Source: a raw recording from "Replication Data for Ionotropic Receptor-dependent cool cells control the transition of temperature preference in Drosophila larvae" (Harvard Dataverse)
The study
The authors ask how temperature preference is set at different larval ages, testing the dorsal organ cool cells (DOCCs: three sensory neurons per side, each with a dendrite bulb) and their ionotropic receptors.

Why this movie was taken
It is one of 21 recordings made to compare DOCC calcium at 72 and 120 h after egg laying. This is the head of a live 120 h (late third-instar) larva held in PBS between slide and coverslip. Ir21a-Gal4;UAS-GCaMP6m labels DOCCs; grey is GCaMP6m fluorescence (brighter = more calcium) plus background, probably cuticle/tissue autofluorescence. Nothing is labelled, and not all DOCCs need be in view. Single panel, 25x, each frame a maximum projection of a z-stack; 0.298 µm/pixel (about 226 µm wide); 86 frames, 2.46 s apart, 0-208.7 s. Nominal protocol: about 26 °C for 30 s, then cooling towards 14 °C at 30-60, 90-120 and 150-180 s (about frames 13-25, 38-50, 62-74), each followed by 30 s rewarming; actual timing may be several seconds off. Slight blur, fixed contrast for this movie only, no motion correction: movement and focus shifts can change brightness.

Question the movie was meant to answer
Does DOCC fluorescence change during the temperature cycles at this age, and if so when, in which direction and by how much?

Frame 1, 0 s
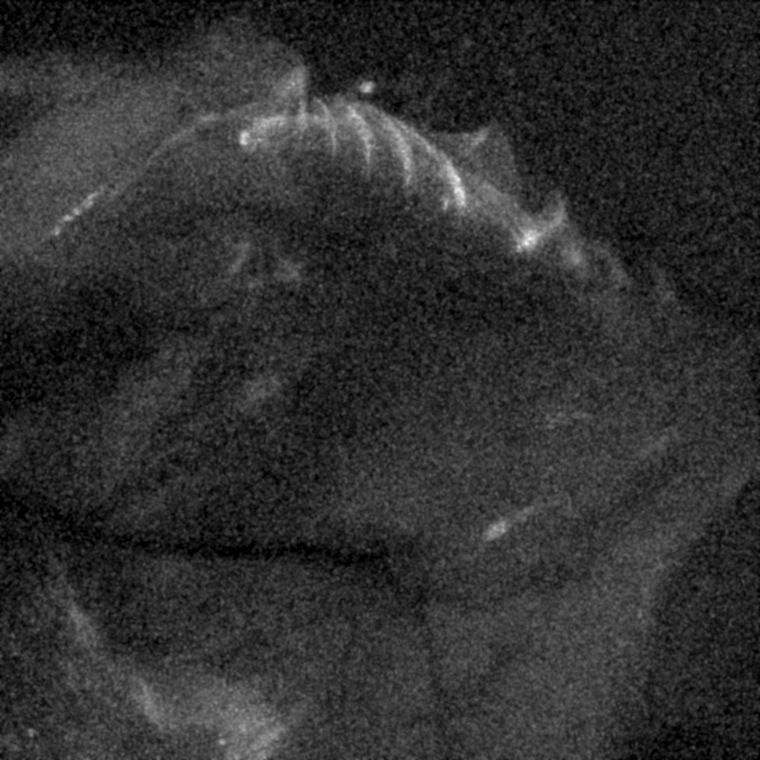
The dorsal organ cool cells (DOCCs) are thermosensory neurons at the larval head tip, three per side. Each sends a dendrite ending in a bulb into the dorsal organ and an axon to the brain. In other work, cooling excites them through Ir21a acting with Ir25a and Ir93a, probably as a receptor complex in the dendrite bulb; depolarisation then raises calcium, while warming quiets the cells. Here GCaMP6m reports that calcium, and three cooling steps from about 26 °C will test whether these neurons still respond at 120 h, shortly before pupariation.

The larva is nominally at its warm baseline, so cool-cell drive should be well below its maximum but need not be zero: on cooling ramps from 33 °C, two of the three DOCCs (A-type) switch on near 32 °C and the third (B-type) near 26 °C (PMC11459462). The best DOCC candidate is a small, dim body several micrometres long, deep in the head, tapering into a faint process; it could be a soma with its dendrite, or a bulb. Fainter patches elsewhere in the head cannot be assigned. The strongest signal comes from curved ridges and pointed folds along the head margin, most likely autofluorescent cuticle around the mouth, so it says nothing about neural activity. The candidate's visible signal fits resting GCaMP, but one frame cannot separate basal calcium from reporter level or autofluorescence. A rise locked to cooling, without matching change in the cuticle, would identify it as a DOCC.

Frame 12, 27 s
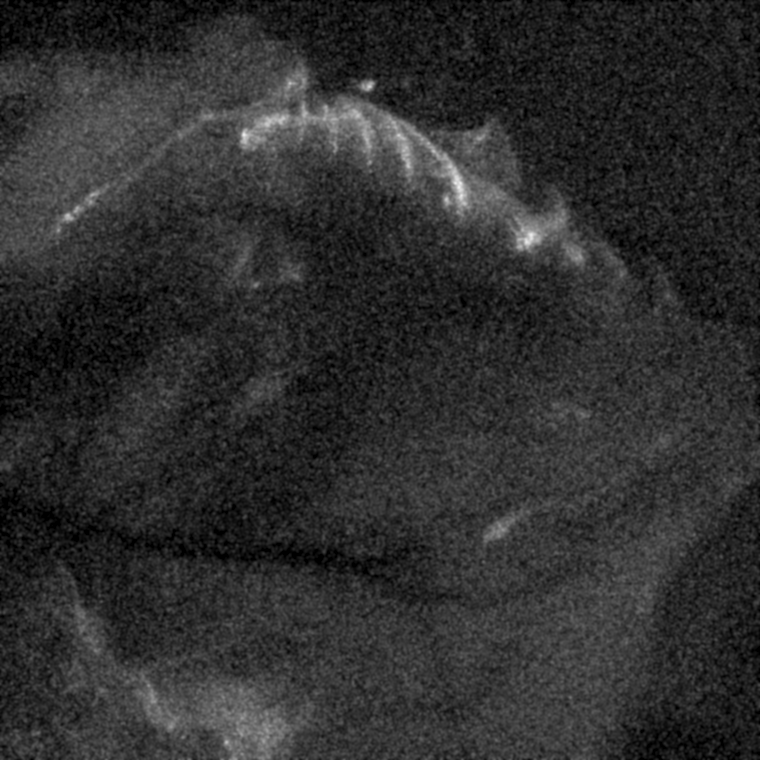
The cool cells hold a steady level through the warm baseline: the candidate DOCC stays dim, without a sustained rise, decline or transient above frame-to-frame flicker of about a tenth of its signal. That is what a cooling-activated neuron should do while temperature holds near 26 °C, with a constant, possibly partial, receptor drive balanced by pumps and exchangers. It is also what an unresponsive cell or an autofluorescent structure would do, so this interval supplies a baseline but not an identification.

The candidate's outline and thin process vary slightly in sharpness between frames, but its total signal does not fall, so a small focus change explains this better than falling calcium. The larva itself is almost still: mouth and neuron shift by less than a micrometre. The fainter patches deeper in the head also hold steady. The first nominal cooling step is about to begin.

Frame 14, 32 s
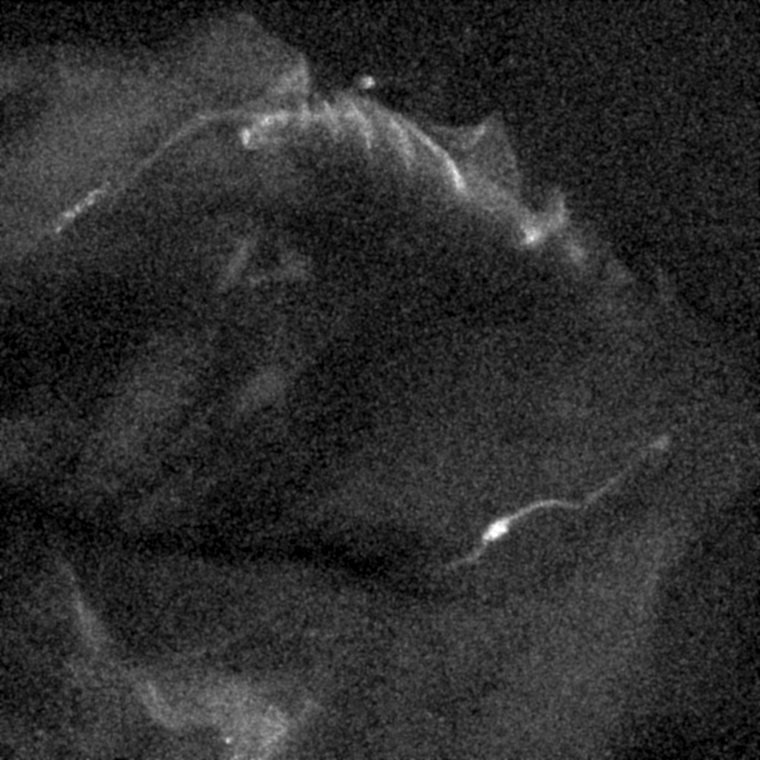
The candidate has abruptly raised its calcium at about the nominal start of cooling, as expected of a cool cell. The soma's GCaMP6m fluorescence is flat until 29 s, when only a faint axon stub starts to show, then jumps within one 2.5 s frame. The cell body brightens most, and a long process appears with it, running about 55 µm to a small swelling near the head surface, while the shorter process at the opposite pole strengthens. The compact body is therefore probably the soma rather than the bulb, with a dendrite ending in its bulb and the start of an axon.

Receptor current in the bulb probably depolarises the whole neuron, opening voltage-gated calcium channels in the soma and neurites. Background light from the whole head drops by about 6% at 29 s, probably a thermal focus shift as the stage begins to cool; if so, the neuron responds within a few seconds, to a small or falling temperature change. The cuticle dims slightly rather than brightening, so focus may sharpen the processes but poorly explains the jump. Only one neuron clearly responds; repetition at the next cooling would strengthen the identification.

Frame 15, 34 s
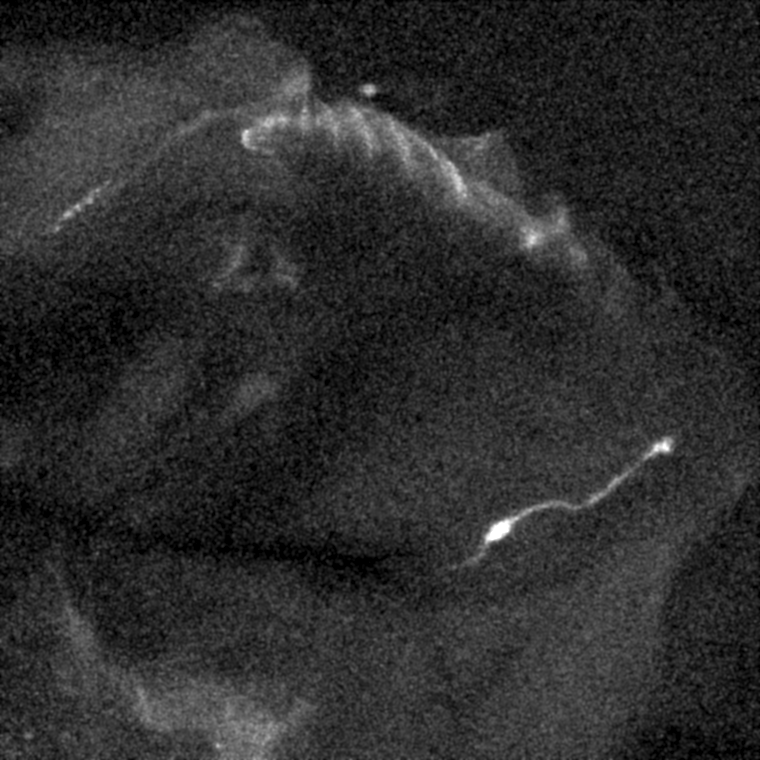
The cool cell's calcium is still climbing, and the rise now fills the dendrite out to its tip. At 32 s the soma dominated; by 34 s the whole dendrite is brighter and the swelling near the head surface, faint before, has become a compact bright knob. This strengthens its identification as the dendrite bulb, where other work places the Ir21a complex. The soma is brighter too, but it looks close to the display ceiling, so its gain may be underestimated. The axon stub changes little.

The bulb's later brightening need not mean that excitation starts in the soma. Electrical spread is far faster than one frame, so the lag probably reflects local calcium entry and buffering, or z-planes sampled at different moments within the stack. Calcium diffusing from the soma is too slow to cover about 55 µm in this time. The cuticle folds shift without comparable brightening, which argues against a global focus or illumination change. No second DOCC is evident.

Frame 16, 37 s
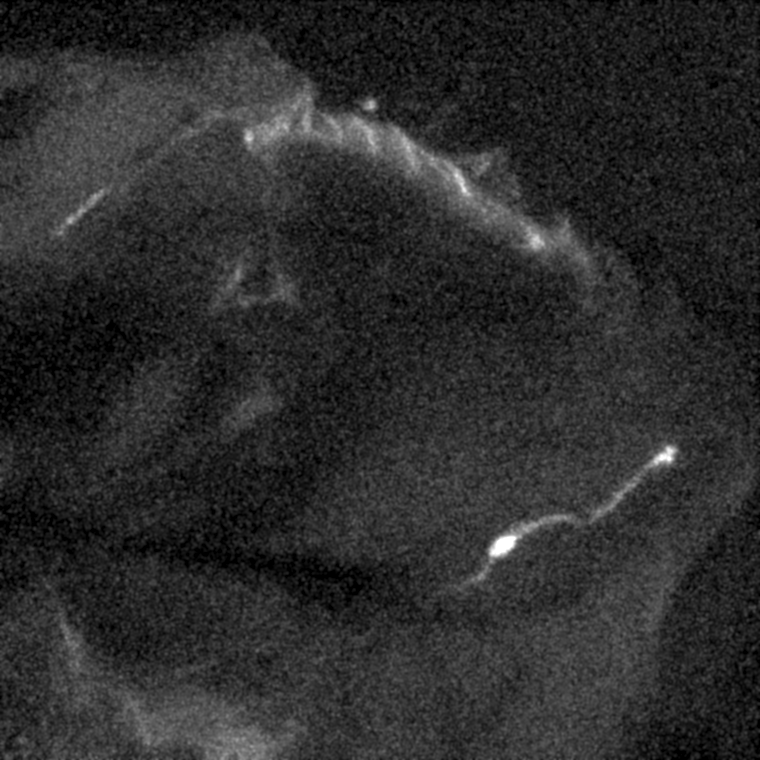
The cool cell holds its calcium high as the nominal cooling continues, and the steep phase of the rise seems to be giving way to a slower one. The soma stays at or near the display ceiling, so a further rise there could be hidden. The bulb, which has more headroom, looks somewhat larger and brighter, and the axon stub is slightly clearer. Sustained receptor current in the bulb, with continuing calcium entry through voltage-gated channels, probably now comes closer to balancing pumping and buffering. GCaMP6m's slow decay would also help hold the signal up.

The dendrite has not clearly gained calcium. It looks broader and softer, with a faint break at its bend, while the soma has shifted about 5 µm and the bulb about 3 µm. Head movement between z-planes explains this better than a local calcium drop or a change in the dendrite itself. The same movement makes the small bulb and axon gains tentative. No second DOCC has appeared.

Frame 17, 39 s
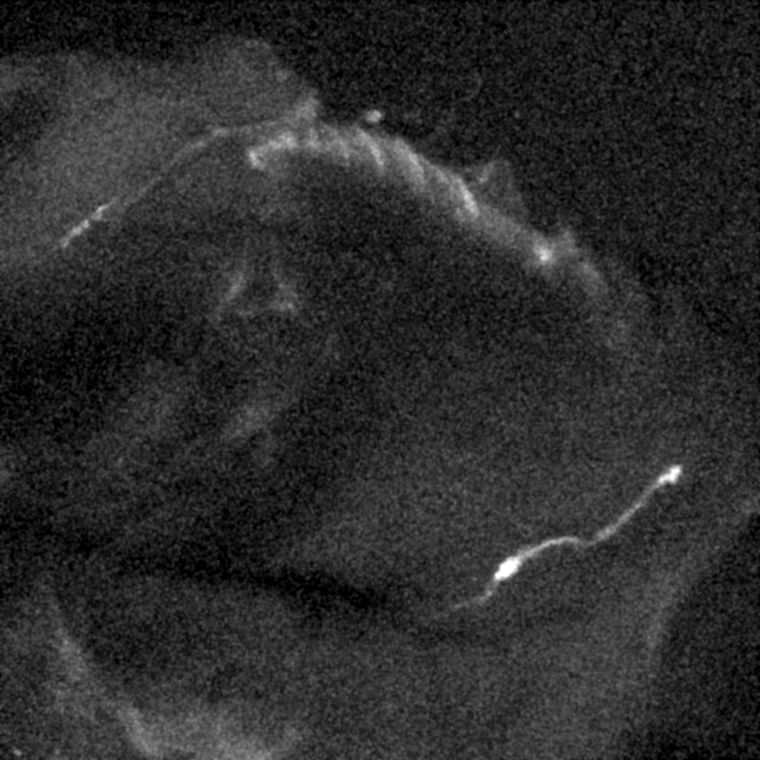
The cool cell stays strongly excited about 9 s into the nominal cooling step, with calcium near a plateau rather than still climbing steeply. The soma remains at or near the display ceiling, so small changes there are hidden. The bulb is at least as bright as before, and there is no sign of the signal falling back. Continuing receptor drive probably keeps calcium entry close to clearance, although GCaMP6m's slow decay could mask a modest decline.

The dendrite is now thin and continuous through its bend, which supports movement as the cause of the earlier break. The axon can be followed a little farther, but sharper focus explains this as well as more calcium does. Soma, bulb and cuticle folds have all shifted about 5-7 µm in a similar direction, so the head moved as a whole. The bulb looks unevenly lobed; this may be its own structure, movement between z-planes, or overlap with a neighbouring ending. No second soma has lit up.

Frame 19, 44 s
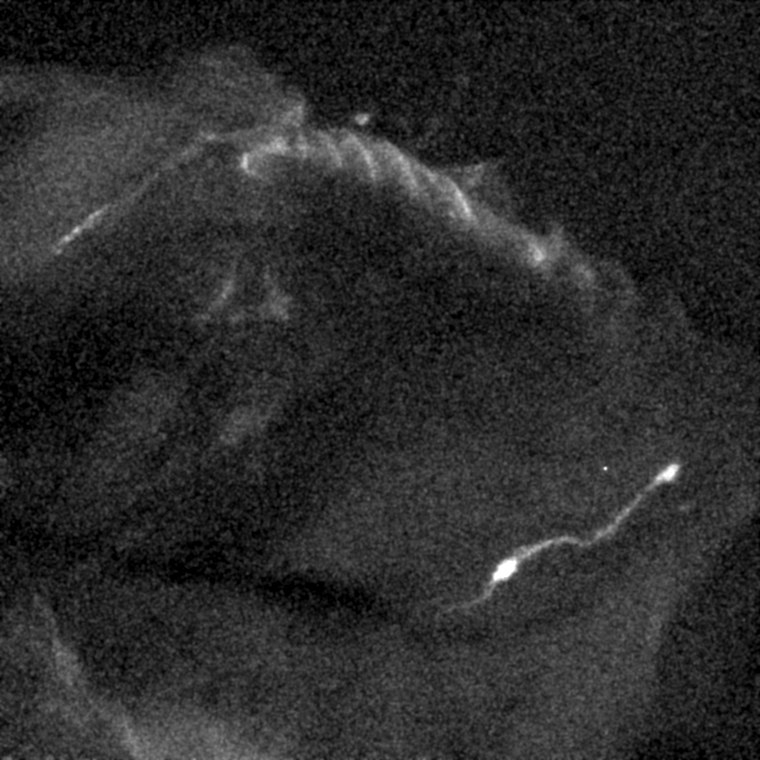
The cool cell keeps its calcium high, with no visible decline in soma, dendrite or bulb about 14 s into the nominal cooling step. The plateau has now lasted long enough that GCaMP6m's decay, roughly a second or so in other neurons and somewhat slower in the cold, cannot be its main support as I suggested earlier. Calcium entry must be continuing, probably because receptor current in the bulb keeps the neuron depolarised while the temperature falls. This movie cannot yet tell whether the cell is following the fall itself or the low temperature reached; a decline while the larva was held cold would point to the former. The soma is still near the display ceiling, so a modest rise or sag there would be hidden.

The bulb looks more compact and less lobed by 44 s, which makes movement or z-sampling a likelier cause of its earlier shape. The mouth cuticle has moved about 3-4 µm, but the neuron only about 1 µm, so the head deformed slightly. No second DOCC soma has appeared.

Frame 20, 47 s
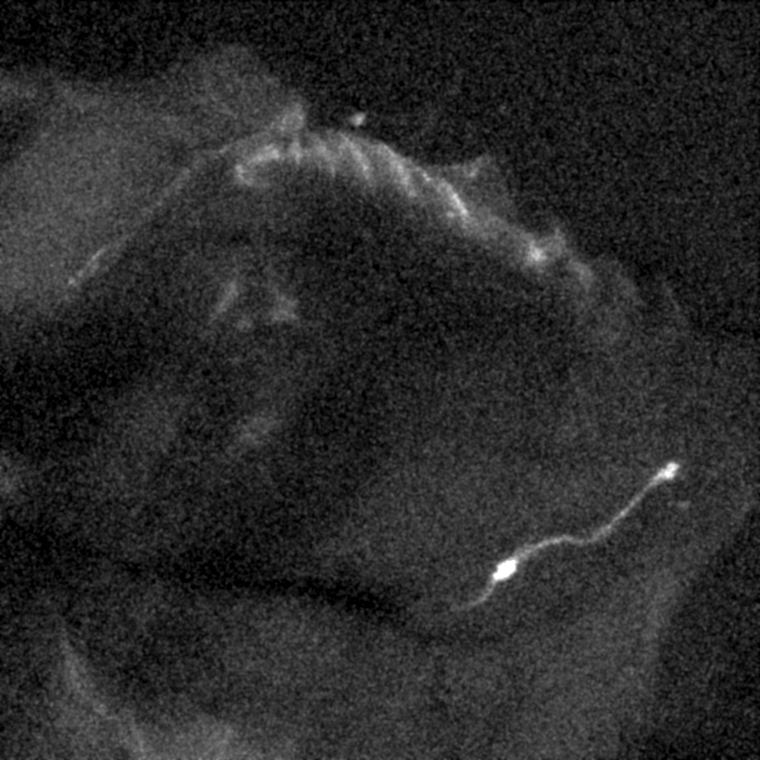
The cool cell is still holding its calcium plateau about 17 s into the nominal cooling step. The soma stays near the display ceiling, and the bulb and dendrite remain bright, so receptor drive in the bulb probably continues to match calcium clearance. The bulb is about a tenth weaker than at 44 s and the axon fades out a little sooner, but small focus changes explain this as well as a calcium decline would.

A very faint spot has begun to show about 11 µm from the bulb. It is only just above background, so it may be a second sensory ending starting to gain calcium or tissue moving into focus.

The rest of the head moved more than the neuron. A cuticle edge on the far side of the mouth shifted about 10 µm and dimmed, and the deeper patches shifted a few micrometres, while soma and bulb moved less than about 1 µm. Head or pharyngeal muscles probably pulled on that side, and the cell's steady signal through it argues against movement producing the plateau.

The bulb again looks two-lobed although it barely moved, so I was too quick at 44 s to favour movement; real bulb structure or a second overlapping ending remains possible.

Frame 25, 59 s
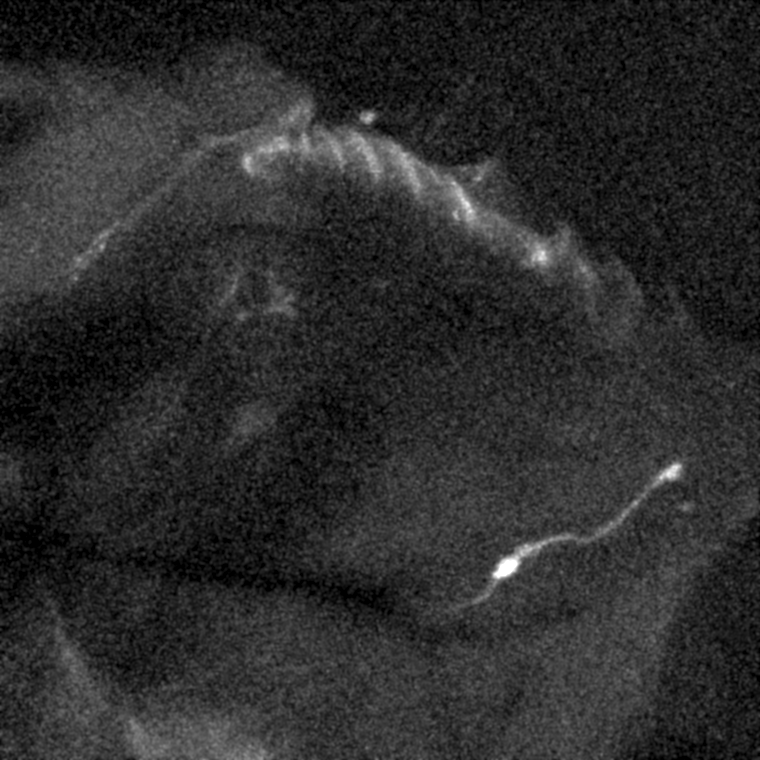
The cool cell keeps its calcium elevated almost to the nominal end of cooling, about 27 s after the rise began. The soma stays near the display ceiling throughout, and the dendrite remains continuous and bright. The bulb, which is less affected by that ceiling, has sagged by about a quarter since its 44 s peak. This could be a modest calcium decline, through weakening receptor drive or adaptation, but a small focus change could contribute.

Receptor current in the bulb is therefore probably still keeping the neuron depolarised, with at most partial adaptation. If temperature is still falling, this does not separate a response to cooling from a response to cold itself. Rewarming should now close the receptors and let pumps and exchangers clear the calcium; a prompt fall would show that temperature holds the signal up. Mouth cuticle and background begin to brighten at 59 s, reversing their dimming at the start of cooling, which suggests that the stage is just turning to warming.

The faint spot about 11 µm from the bulb sinks back around 49-52 s, then slowly strengthens to 59 s, before the background has recovered. It may be a second ending gaining calcium as the tissue reaches its coldest, but no second DOCC soma has appeared.

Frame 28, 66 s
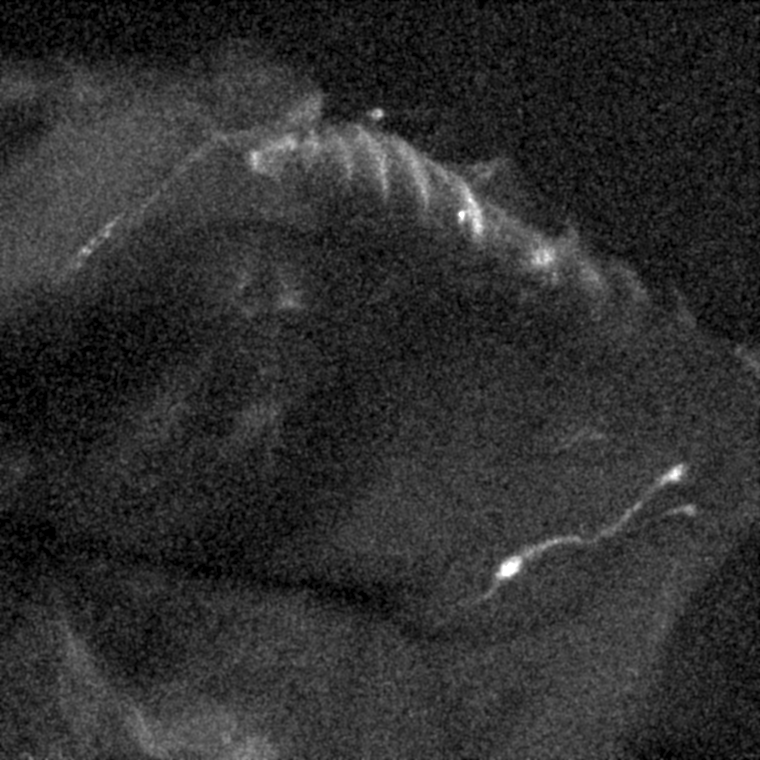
The cool cell has not yet switched off, although rewarming should have begun about 6 s ago. Its soma stays near the display ceiling and its bulb remains bright through 66 s. Head background and cuticle brighten between 59 and 64 s, undoing their drop at the first cooling; if both are thermal focus shifts, the stage turned on schedule. Either the tissue around the bulb is still cold, because heat reaches it late, or the receptors stay open until temperature has climbed substantially. Persistence during warming would favour sensitivity to cold itself over the falling phase alone, but only if the tissue has warmed. The dendrite dims slightly around its bend and the axon is harder to follow, which could be early calcium clearance but also a focus change.

The spot about 11 µm from the bulb more than doubles in brightness at 61 s, showing a short process, as a faint streak appears deeper in the head and the mouth folds sharpen. That jump is therefore probably mostly focus. But the spot had already strengthened during late cooling, and it loses about a third of its signal by 66 s while the streak and folds hold. It could be a second ending with a weak calcium response, not simply cuticle.

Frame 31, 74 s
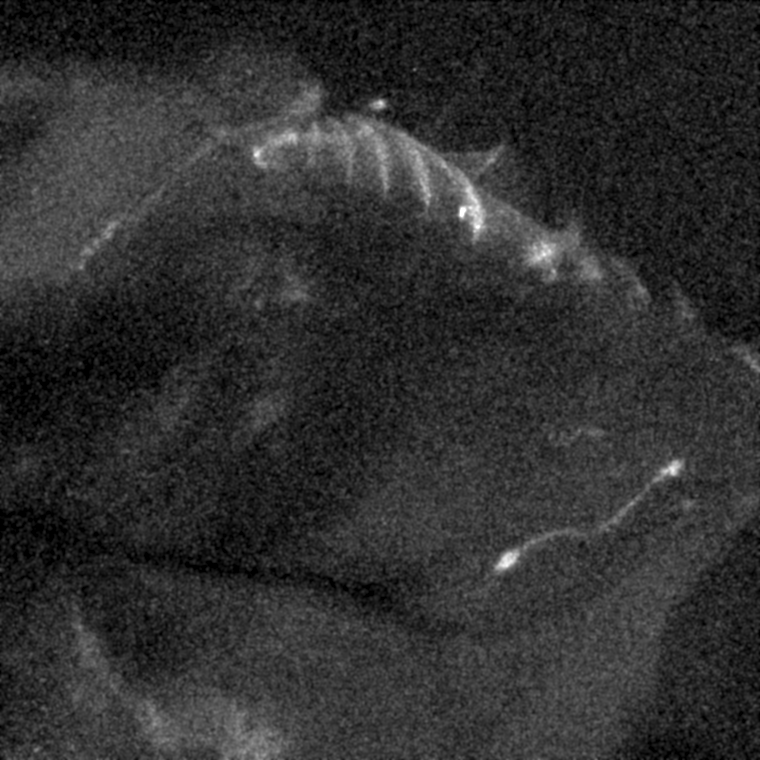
The cool cell now seems to be starting to switch off, about 10-14 s into the nominal rewarming. Its soma holds near the display ceiling through 69 s, then its brightest core shrinks and dims by 74 s. The dendrite becomes thinner and fainter, the axon almost disappears, and the bulb loses a little intensity. The mouth cuticle stays as bright and sharp over the same interval, so general dimming is unlikely, though the neuron shifted about 2-3 µm and a local focus change could contribute.

Warming is probably closing the bulb's receptors, so that pumps and exchangers begin to outpace calcium entry. The fall is partial: soma and bulb remain far above their warm baseline. Clearance and GCaMP6m unbinding are probably faster than this, so the pace more likely reflects gradual tissue warming and lingering receptor drive.

The short process near the bulb also fades. It could be another sensory ending losing calcium or tissue leaving focus.

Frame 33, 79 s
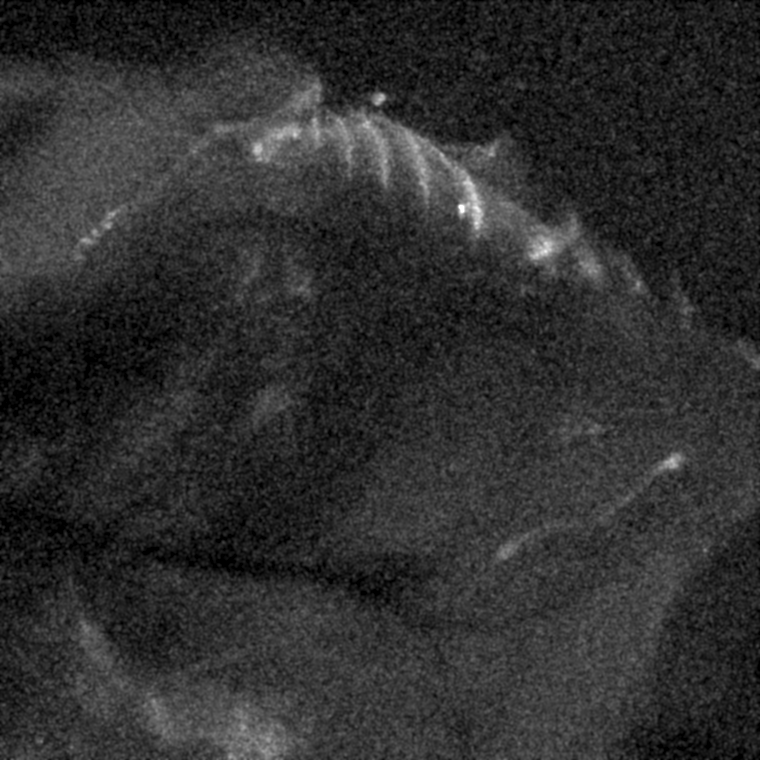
The cool cell is now switching off quickly: its soma loses most of its visible calcium signal over about 5 s, dimming clearly by 76 s and again by 79 s. The dendrite fades with it, especially around its bend, and the axon is no longer traceable. The mouth cuticle only softens slightly and the neuron shifts about 2 µm, so focus alone poorly explains the loss. Warming has probably closed enough receptors to let the membrane repolarise, shutting voltage-gated calcium channels while pumps and exchangers clear what remains. The gradual decline I described at 74 s was only its beginning.

The bulb dims less and now outshines the soma, reversing their order during the rise. Residual receptor current could still admit calcium there, though slower local clearance or a focus difference between the two could contribute. Recovery differs along the cell: the bulb and nearby dendrite are still far brighter than at the warm baseline, while the soma has already dropped below its starting level.

